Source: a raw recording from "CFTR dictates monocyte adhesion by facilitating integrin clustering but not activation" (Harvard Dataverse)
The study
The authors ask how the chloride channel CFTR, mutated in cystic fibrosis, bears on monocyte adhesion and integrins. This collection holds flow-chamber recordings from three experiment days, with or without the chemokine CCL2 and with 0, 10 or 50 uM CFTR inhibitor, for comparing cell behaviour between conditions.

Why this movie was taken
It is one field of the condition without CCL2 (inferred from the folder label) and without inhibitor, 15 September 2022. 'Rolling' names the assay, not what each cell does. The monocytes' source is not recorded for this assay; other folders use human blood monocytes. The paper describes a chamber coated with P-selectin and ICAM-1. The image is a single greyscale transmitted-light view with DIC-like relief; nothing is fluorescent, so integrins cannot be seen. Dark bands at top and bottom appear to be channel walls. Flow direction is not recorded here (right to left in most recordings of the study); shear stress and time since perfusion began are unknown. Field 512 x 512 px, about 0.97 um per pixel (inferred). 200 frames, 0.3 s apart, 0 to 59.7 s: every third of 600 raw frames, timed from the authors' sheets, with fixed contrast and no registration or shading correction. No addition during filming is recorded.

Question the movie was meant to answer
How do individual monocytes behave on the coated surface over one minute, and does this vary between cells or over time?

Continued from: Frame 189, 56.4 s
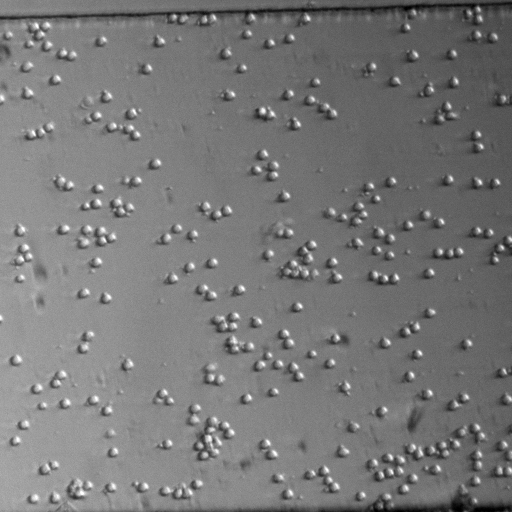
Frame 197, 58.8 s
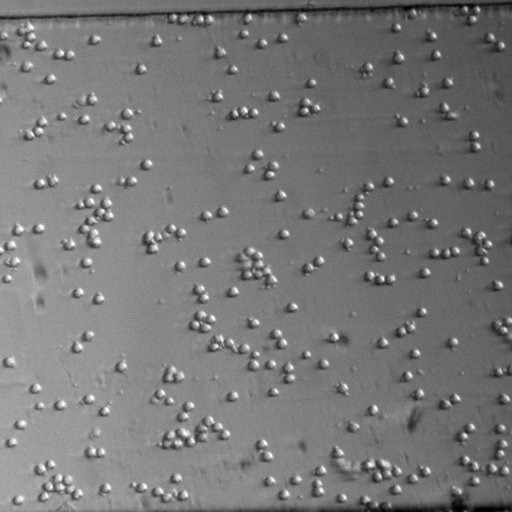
Monocytes that lose their grip are being caught again beside slower cells, while the best-anchored members stay behind. Mid-channel, a small group creeps past a single, then streaks away at 57.6 s; by 57.9 s it has probably settled beside near-stationary cells roughly 100 µm downstream, where a cluster of about five holds. The single it passed shifts only about 3 µm.

The compact raft near the lower wall unrolls by 57.3 s: bodies swing forward about 30 µm onto a bound single and nearly hold, while rear cells scarcely move. A small bunch of three or four just above also tips forward, folds back together by 57.3 s and then keeps travelling at about 18 µm/s, several times faster than the singles around it. Its folded shape probably leaves few cells gripping the surface.

The long oblique row near the right edge collapses after 57.9 s and smears forward at 58.8 s, so its hold lasted only seconds. One lower-left cell remains fixed as its partner creeps about 7 µm, so unequal grip persists without added CCL2; its molecular basis stays unseen.

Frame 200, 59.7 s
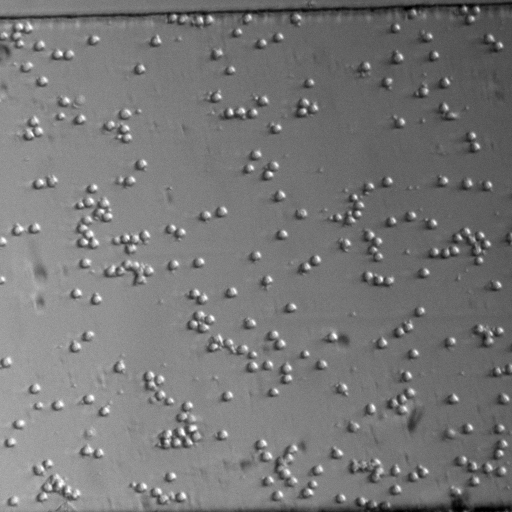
Over the last second the monocytes repeat the pattern seen since flow strengthened: groups surge and are caught, leaving firmly held members behind. A mid-channel cluster of about ten lets go after 59.1 s and covers roughly 110 µm by 59.7 s, fastest at first. It leaves two cells behind and crosses two singles that shift only about 6 µm, so contact does not always dislodge a bound cell.

The smearing row at lower right splits: part stays, while the rest lands about 45 µm downstream by 59.1 s beside bound cells and slows. The lower raft's front holds as rear cells pile onto it. The travelling bunch just above it blurs at 59.4 s and lands about 20 µm on. The nearby cluster of about five and several lower-left singles barely move.

Across the minute, bound cells were mostly still while flow was slow and have rolled at roughly 2 µm/s since it strengthened around 20–23 s. Such force-dependent rolling fits short-lived selectin bonds, while a few cells hold nearly throughout, perhaps through more selectin bonds or some integrin engagement.

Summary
Flow carries monocytes over a surface reported to carry P-selectin and ICAM-1, and they are repeatedly captured, roll, let go and are recaptured. The minute has two parts. Until about 15 s free cells drift slowly, near 200 µm/s in one case, and most bound cells hardly move, apart from occasional hops of about 20–70 µm. Between about 15 and 23 s the flow strengthens: free cells' streaks lengthen from about 30 to over 100 µm, and the median speed of bound cells climbs from 0.3 µm/s or less to a peak near 3.5 µm/s, then stays around 2–2.5 µm/s. This is what PSGL-1 to P-selectin bonds would do if each carried more force.

Groups roll collectively throughout, pivoting on anchored cells, unrolling, folding and shedding members. After the flow rises they lunge and catch, and between 25.8 and 28.2 s several tear free, one at about 450 µm/s, sweeping bound cells away. Later groups are mostly recaught within a second, often beside slow cells (33.0–59.7 s). Bound cells number roughly 200 at first, dip by about a tenth at 27–30 s, and reach roughly 250 by the end, so capture outpaces loss even in the stronger flow. No cell visibly spreads.

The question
The movie answers the behavioural question partly. Behaviour changes clearly over time, but most of the change follows the flow, so the first 20 s and the rest should not be pooled: of 69 cells tracked across it, nearly nine in ten moved faster afterwards. The left-edge trio held almost still to 22.2 s, crept by 23.7 s and let go at 24.0 s. A second field of the same condition rolls at the later speed for its whole minute. Behaviour also differs between cells: most roll, while at least six barely move after 23.7 s, at most about 2 µm in 36 s. The flow rate, and whether it was changed deliberately, are not recorded. Crowding and blur make identities through fast moves uncertain. One field cannot show whether integrins contribute or how CFTR inhibition or CCL2 would change this.

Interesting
1. The flow step is an unplanned test of bond strength. Nearly the whole bound population speeds up together, yet more cells end up bound. Sure of the shift in free and bound cells, fairly sure that flow caused it. Test: recover the pump record, and repeat with stepped shear stress, comparing conditions only at matched flow.

2. Bound monocytes seem to catch passing ones (21.9, 49.2, 57.9 s), perhaps through L-selectin and PSGL-1, as reported for monocytes (PMC6527602), and clusters behave as mechanical units whose speed may reflect drag per surface bond. Moderately sure of the association, unsure of the cause, since wakes or patchy coating could contribute and cells also land alone. Test: compare captures with randomised positions, dilute the cells, block L-selectin, image from the side.

3. A few cells hold in both flows without added CCL2, including an upper-left single, a lower-left single and a pair at the upper wall. More selectin bonds, coating hot spots or active integrins could explain them; in neutrophils, P-selectin under flow can itself extend β2 integrins within about half a minute (PMC9692129). Sure of the holding, unsure why. Test: block LFA-1 and Mac-1, omit ICAM-1, use activation-reporting antibodies, map the coating.

